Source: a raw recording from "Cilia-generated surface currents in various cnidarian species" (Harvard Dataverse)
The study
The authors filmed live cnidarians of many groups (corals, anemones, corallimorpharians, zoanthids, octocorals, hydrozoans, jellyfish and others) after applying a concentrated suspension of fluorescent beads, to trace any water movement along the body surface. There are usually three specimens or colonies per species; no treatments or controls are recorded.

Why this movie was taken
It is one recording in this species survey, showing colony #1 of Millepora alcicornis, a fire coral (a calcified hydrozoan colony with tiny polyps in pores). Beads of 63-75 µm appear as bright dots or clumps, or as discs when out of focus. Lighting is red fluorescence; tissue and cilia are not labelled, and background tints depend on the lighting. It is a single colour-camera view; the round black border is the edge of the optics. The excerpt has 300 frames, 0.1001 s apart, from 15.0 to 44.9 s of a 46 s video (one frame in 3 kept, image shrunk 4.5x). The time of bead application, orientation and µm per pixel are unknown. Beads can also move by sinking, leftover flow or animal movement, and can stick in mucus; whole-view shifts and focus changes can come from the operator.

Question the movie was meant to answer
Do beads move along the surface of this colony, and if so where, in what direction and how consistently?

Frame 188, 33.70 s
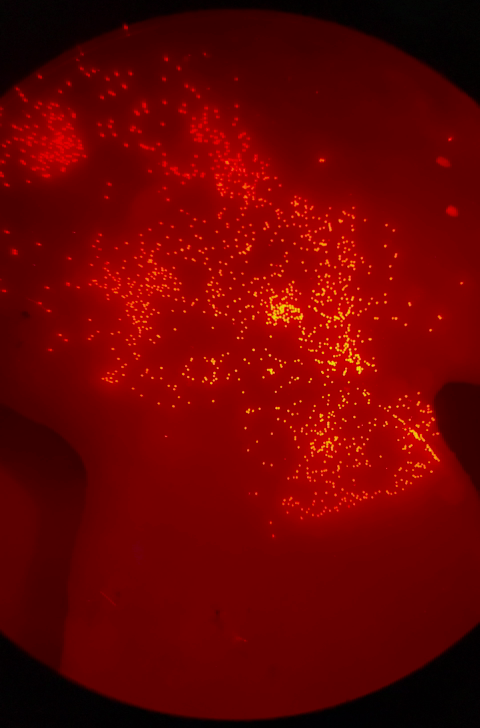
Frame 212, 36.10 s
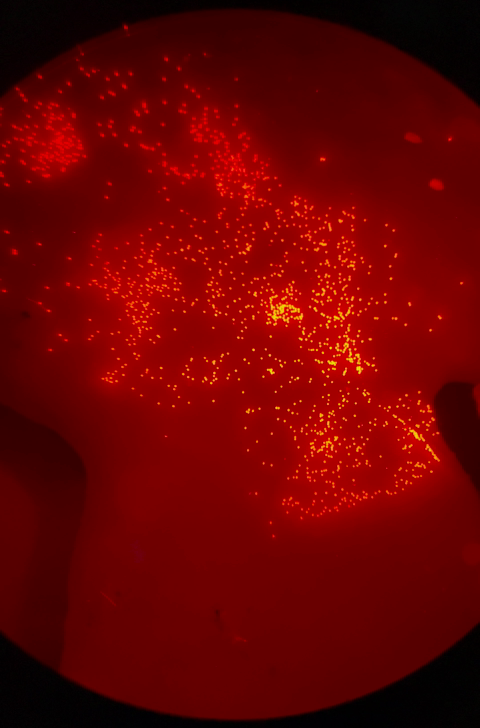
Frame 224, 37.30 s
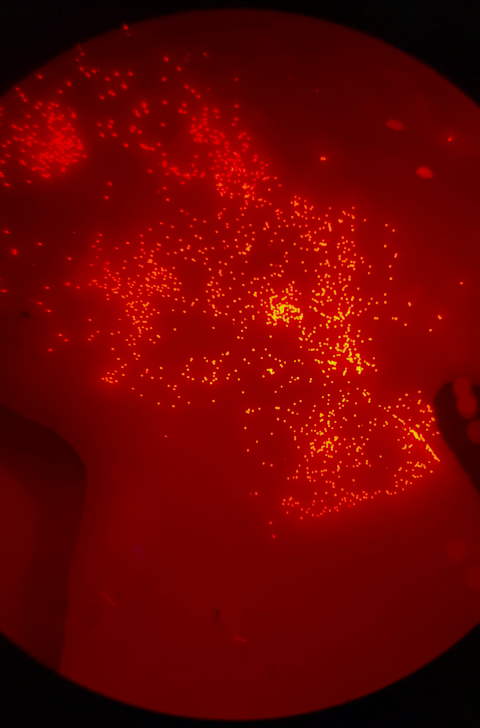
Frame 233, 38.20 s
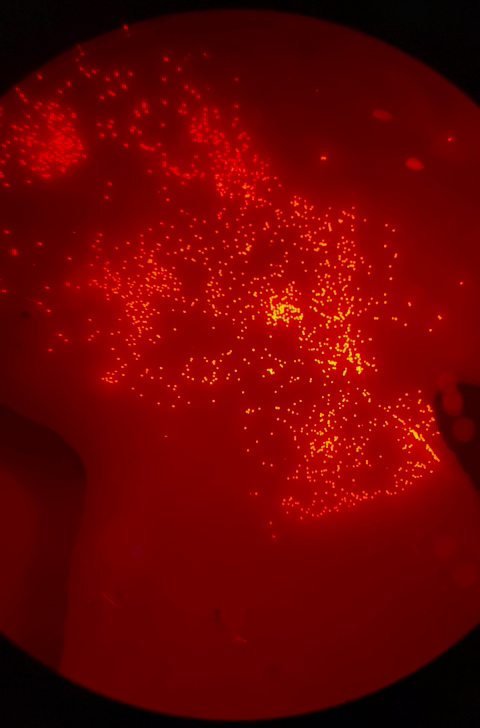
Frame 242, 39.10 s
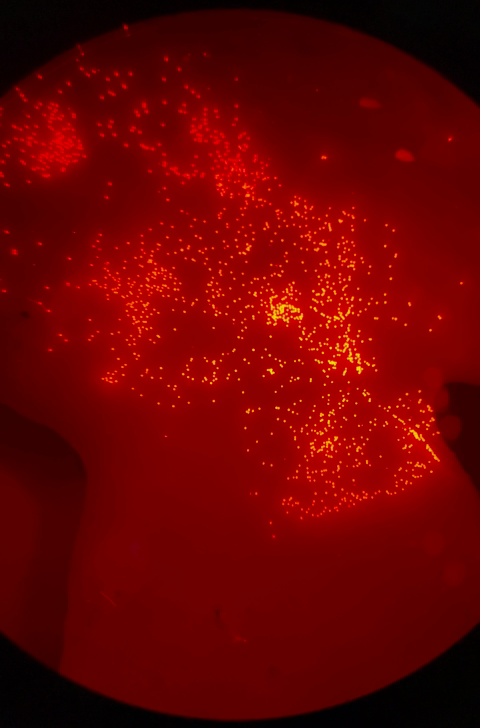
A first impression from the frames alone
Focused surface grains move steadily at about 0.1 mm/s on headings unlike the suspended beads. Seen: a grain in the upper cluster slides outward and up while discs overhead go inward, and a far-flank grain keeps about 0.1 mm/s toward the middle for many seconds among resting neighbours. Neither speeds up or turns as suspended beads do. Established: epidermal cilia drive surface flow in stony corals. Inference: a thin layer with its own direction lies against the tissue. This is the best candidate here for ciliary transport, but a return flow beneath a recirculating current would look the same.

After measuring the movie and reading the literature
Drifting beads over fire coral, probably passive
A few beads on a fire coral come loose and drift, two of the three followed going against the beads overhead, but they gain and lose speed in a way that suits beads leaving or settling onto the surface in residual water, so the film gives no good evidence that the coral drives a surface current.

What cannot be tested comes first: this single view has no bead height, wall-normal profile, cilia label, inhibitor or dead control, so the cause of the drift is inference. Bead width did not supply height.

What is seen is real. View drift is at most 0.24 px. I followed the two grains that the reader named and a third. Two of the three, at the upper cluster and upper left, travel up and right while discs over that region go down and left at 22-33 px/s. The flank grain moves towards the middle. At an inferred 23 um per pixel, typical speeds are about 0.1 mm/s.

'Steady' fails in three of three. Each starts from rest, at its own time, and accelerates for ten seconds or more; the flank grain then slows. A fourth grain on the left brakes from 12 px/s to a lasting stop. A 31-frame filter smooths these changes, but the unfiltered kymographs show them too.

Are nearby surface beads carried along, as a ciliary layer would do? At the two opposed grains, none of 48 neighbours moved more than 1 px with the grain and 11 moved against it. At the flank the result goes the other way: 12 of 31 creep with the grain and 2 against, though only by a median 0.6 px.

Colony #2, the one other movie, gives further evidence. Its drifting beads wobble near 1.8 Hz (possibly aliased, as one frame in three was kept). In 10 of 10 fast stopping tracks the wobble falls with speed, and in 6 of 6 fast starting tracks it rises, as expected where water motion dies out at the surface. Counting slow tracks, 4 of 41 disagree, and the wobble-to-speed ratio is not constant. In the main movie the same test is no better than a noise band, and the flank grain's wobble grows as it slows, so it is not used there.

The best explanation, about 70%, is passive: beads leave or settle in residual water that slows towards the tissue, with return flow under a recirculation giving the opposed heading. Gravity sliding, ciliary flow and mucus release remain possible; the speed is below the paper's 1 cm/min sinking limit. What loosens a grain is unknown.

The source paper, PMC13111671, reports no surface flow in Millepora and points to these raw films. Ciliary vortices are known on the stony coral Porites (PMC7200650). What is new here is only a measurement of residual drift in two colonies, consistent with the paper's negative result. It extends to no other species.

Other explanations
1. Ciliary layer with its own direction (about 10%). For: opposed heading in 2 of 3 grains; 12 of 31 flank neighbours creep along. Against: smooth starts from and stops at zero; 0 of 48 neighbours carried at the two opposed grains; paper reports no surface flow in Millepora. Not excluded: weak patchy cilia that move only loose grains.
2. Gravity sliding or rolling down relief (about 12%). For: 0.07-0.11 mm/s is below the stated 1 cm/min (0.17 mm/s) sinking limit. Against: a constant slope gives constant speed; all 3 drifters accelerate for seconds; left grain reached about 0.3 mm/s. A varying slope or loosening mucus is not excluded.
3. Mucus tether stretching and releasing (about 7%, and possibly the trigger). For: slow first creep. Against: does not explain sustained motion or stops.
4. Stage, focus or splice artefact (about 1%). Against: drift <=0.24 px.

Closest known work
Nearest: PMC13111671 (opened in part), same species and archive, reports no surface flow in Millepora. Left as new: only a measurement of the residual bead drift, which does not overturn it.
PMC7200650 (opened in part): Porites lutea, cilia-driven vortices 200-500 um near tissue, plane-parallel flow with cilia arrested. Same: near-tissue flow can differ from flow above. Differs: stony coral, side view and inhibitor.
PMC13319206 (not opened; search abstract only): epidermal cilia beat in black corals. Searches 8, 22, 26 found no ciliary flow report for Millepora.

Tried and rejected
Backward single-grain tracker jumped to resting beads; replaced by kymographs. Edge tracks near y=700 are optical-rim artefacts. Bead width as height gauge: no usable trend. Exponential lift-off: speed vs distance r 0.92-0.98, but speed vs time 0.95-0.996, so not claimed. Wobble as near-wall probe in the main movie: not distinguishable from tracking noise, so earlier use of it there is withdrawn; kept for colony #2 only. 'Neighbours stay at rest' withdrawn for the flank. Projection, averaging, excerpting: positions come from single frames; the median or 20th-percentile background only reveals movers. Averaging did not create the motion, but a 31-frame speed filter smooths starts and stops by about 1-3 s. One frame in 3 was kept, so 1.8 Hz may be an alias of a faster wobble. The excerpt omits the first 15 s and bead application, so decay of leftover flow cannot be followed. A top view projects out height.

